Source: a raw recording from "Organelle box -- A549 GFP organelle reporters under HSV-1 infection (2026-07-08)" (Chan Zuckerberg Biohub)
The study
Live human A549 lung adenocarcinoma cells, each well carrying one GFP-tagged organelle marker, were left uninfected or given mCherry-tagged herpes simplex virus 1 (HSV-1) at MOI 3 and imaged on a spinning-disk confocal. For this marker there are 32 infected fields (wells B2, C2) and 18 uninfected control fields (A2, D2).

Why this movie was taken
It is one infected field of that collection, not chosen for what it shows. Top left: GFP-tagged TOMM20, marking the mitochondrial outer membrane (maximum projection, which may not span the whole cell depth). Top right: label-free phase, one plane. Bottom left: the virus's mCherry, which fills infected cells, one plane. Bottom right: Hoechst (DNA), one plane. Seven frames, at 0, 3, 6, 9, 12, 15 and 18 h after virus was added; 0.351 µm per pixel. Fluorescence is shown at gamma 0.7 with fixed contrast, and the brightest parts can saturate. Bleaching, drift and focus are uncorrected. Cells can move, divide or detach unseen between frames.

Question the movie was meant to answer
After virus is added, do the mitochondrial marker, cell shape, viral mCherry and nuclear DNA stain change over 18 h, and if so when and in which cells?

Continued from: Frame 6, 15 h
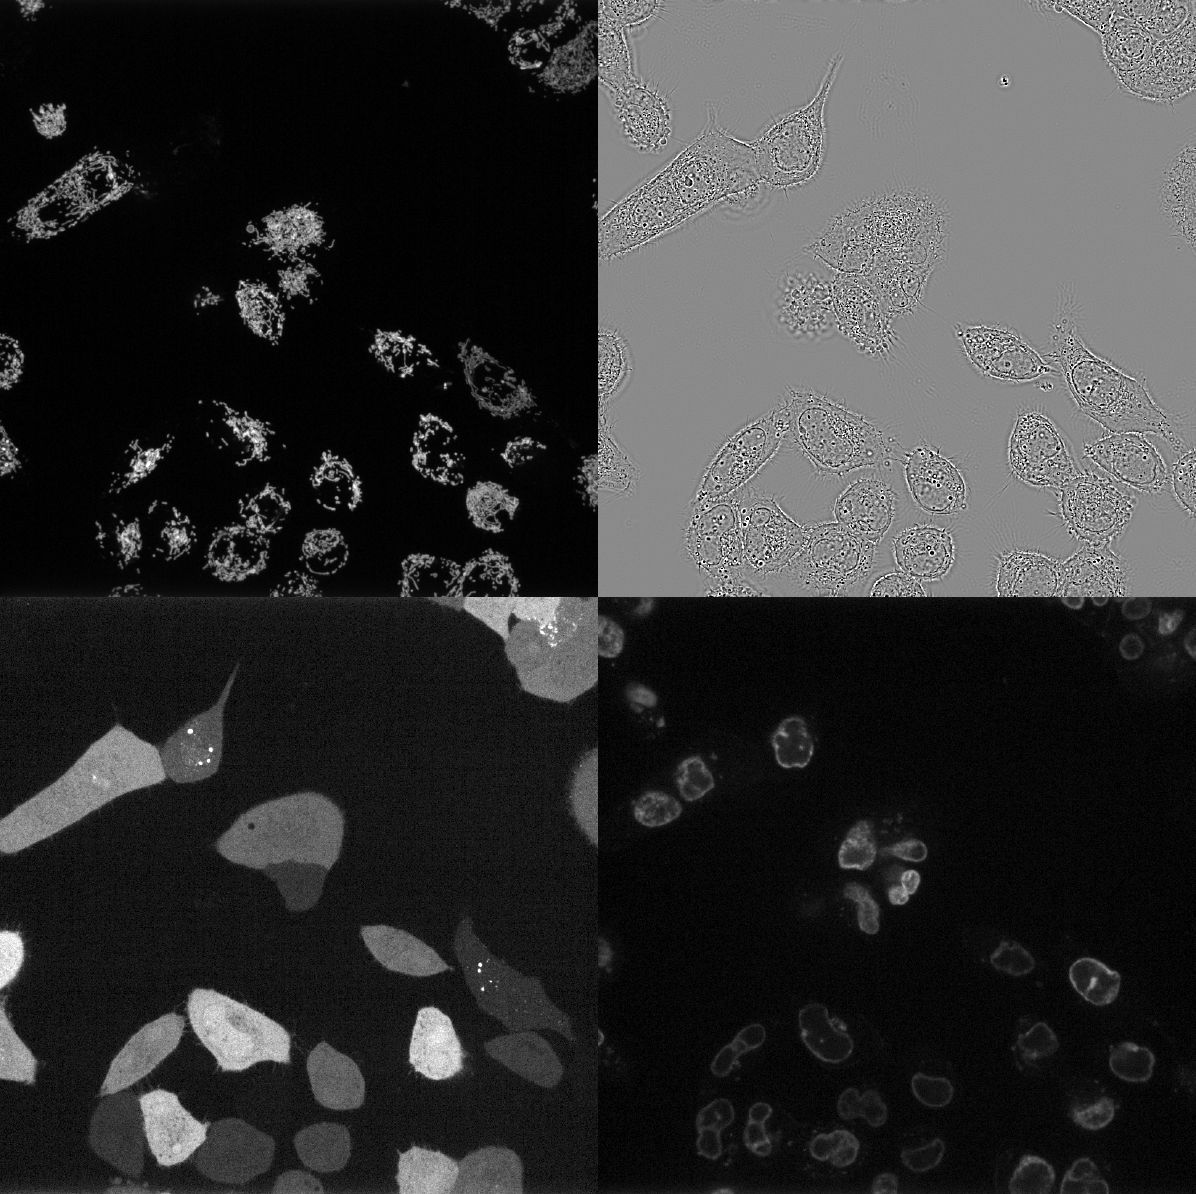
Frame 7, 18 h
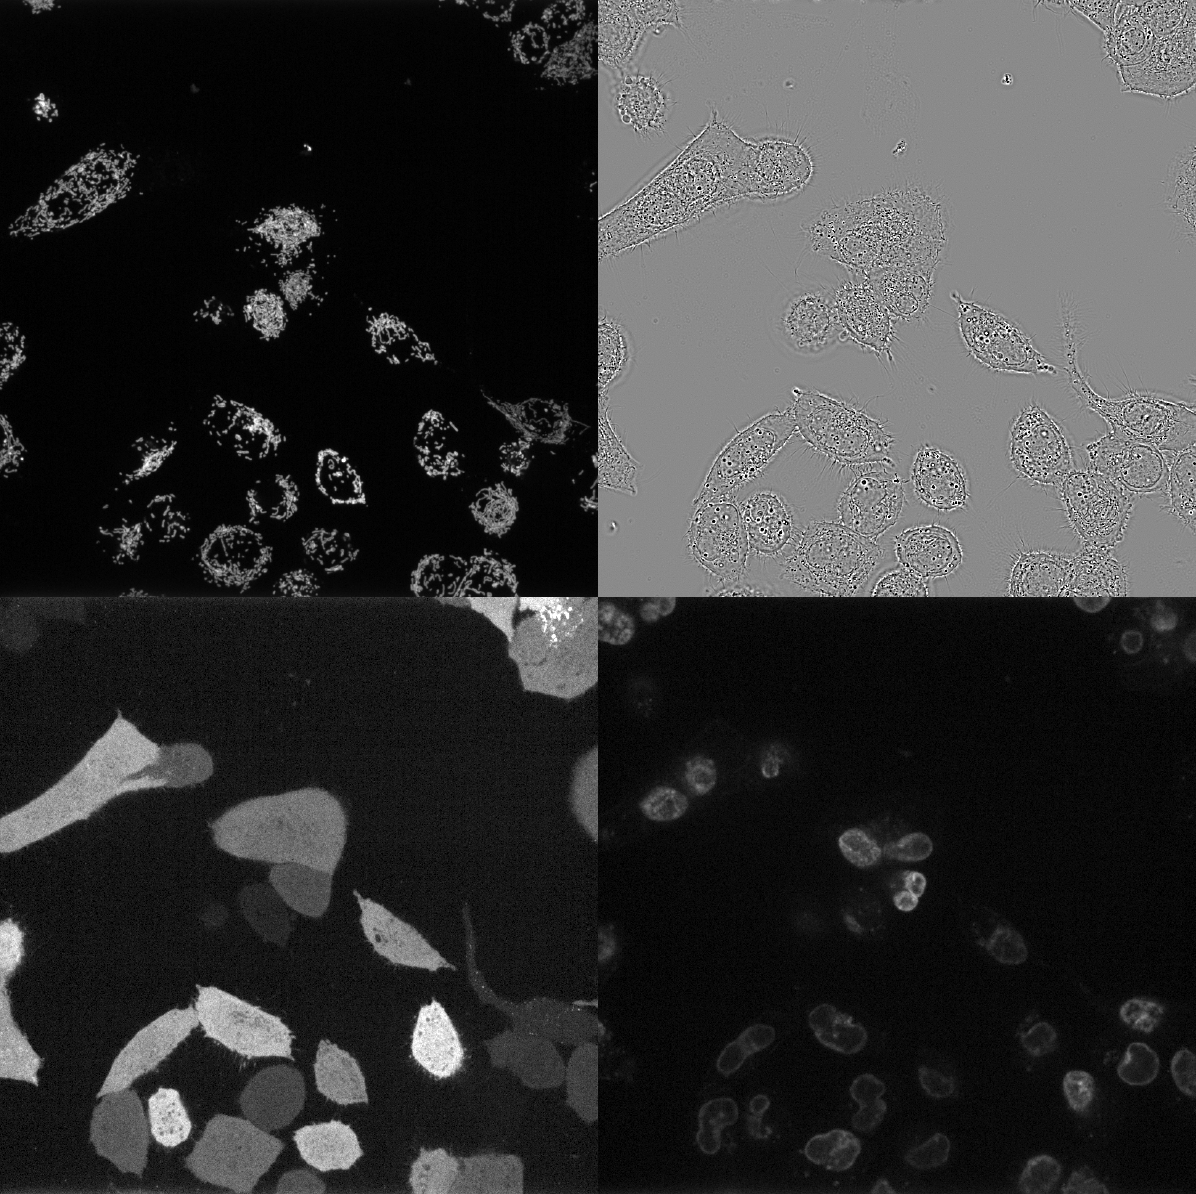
Viral protein expression is now reaching most of the late cells. The central cell that had compacted its mitochondria without reporter is faintly mCherry-positive, as is its blebbing neighbour, which has rounded and smoothed. For these two, silent infection at 15 h now looks more likely than stress alone. Two cells at the upper-left edge and one in the lower patch have also switched on, and another lower-patch cell has jumped from dim to bright, so onset remains staggered; secondary spread is possible.

Some of the brightest cells contract further: one in the lower patch shrinks from about 420 to 240 µm² in footprint, while the formerly triangular lower cell hardly changes. They bristle with retraction fibres and contain mCherry-free spots, probably vacuoles. They still retain mCherry, arguing against lysis. The upper triangular cell has lost its tail and rounded against its neighbour.

Mitochondria across the field are now more broken up than at 6 h, and more so than in uninfected cells of the same age. One strongly positive lower cell arranges them in a peripheral ring, while the dim right-hand cell keeps threads as it moves and trails a long process. A reporter-negative upper-left cell has collapsed its mitochondria into a clump, possibly dying. DNA rims persist but several are fainter, perhaps through bleaching or focus.

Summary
HSV-1 enters cells, uses their microtubules to reach the nucleus, expresses its genes and replicates its DNA there, remodelling its host as it goes. These A549 cells began spread and mCherry-negative, with mostly short mitochondria beside textured nuclei. A dividing pair left mitosis by 3 h, apparently trailing a chromatin bridge, while some cells lengthened their mitochondria. By 6 h many cells had narrowed or rounded onto retraction fibres, when only about three showed faint mCherry. Viral protein rose clearly at 9 h, in about a dozen cells, reached most cells by 12 h and was still switching on in late cells at 18 h. From 9 h host DNA retreated to the nuclear edge in some cells, and by 15 h rims were widespread, probably around expanding replication compartments, as reported for HSV-1 elsewhere [PMC6832731]. Mitochondria went through mixed states and ended mostly as short pieces, rings or compact clusters, although one dim cell kept threads. Some of the brightest cells shrank but retained mCherry, so they had not visibly lysed.

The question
All four readouts change, in a staggered order. mCherry appears at 6 h, strengthens unevenly from 9 h and fills most cells by 18 h. Cell shape changes by 6 h, mostly in cells without detectable reporter: covered area falls from 62% to 40% by 18 h and also falls in two other infected fields, while three uninfected fields spread to 97% or more. Contraction therefore goes with infection. DNA moves from filled nuclei to rims in some cells at 9 h and about two thirds at 15 h; the same measure finds almost none in uninfected nuclei and fewer in the other infected fields. Hoechst fades everywhere, but at 3 to 6 h about three times or more as steeply in infected fields, so bleaching is only part of it. Mitochondria vary from cell to cell and do not follow mCherry tightly, yet connected network length rises to a peak at 6 to 9 h and then falls by a quarter to a third in all three infected fields, with little change in uninfected ones. Late fragmentation is thus infection-linked and agrees with human THP-1 cells [PMC8609356]. Which viral step causes each change is not shown.

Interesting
Two neighbouring upper central cells probably fused between 9 and 12 h. At 9 h faint mCherry stops at their border; from 12 h one evenly labelled body spans both, with two nuclei visible later, one from the dividing pair, while the other daughter beside it keeps a sharp reporter step. Confidence is moderate, since overlap or matching reporter onset could mimic this. A membrane dye with z-stacks, or mixing differently labelled cells, would test it; blocking viral glycoprotein B would test the mechanism.

Host DNA can apparently retreat before reporter appears. Two nuclei are edge-weighted at 9 h with mCherry at background; one cell turns positive by 12 h, the other clearly only at 18 h. The reporter may lag replication or have a high detection threshold. Confidence is moderate because imaging is sparse; frequent imaging with ICP4 or ICP8 labelling, with and without a viral polymerase inhibitor, would test the order.

mCherry gathers into bright puncta in a few cells, including two moderately labelled ones at 15 h. Lysosomal uptake or viral protein aggregates could explain them; confidence in either is low. LAMP1 and capsid labelling would distinguish them.

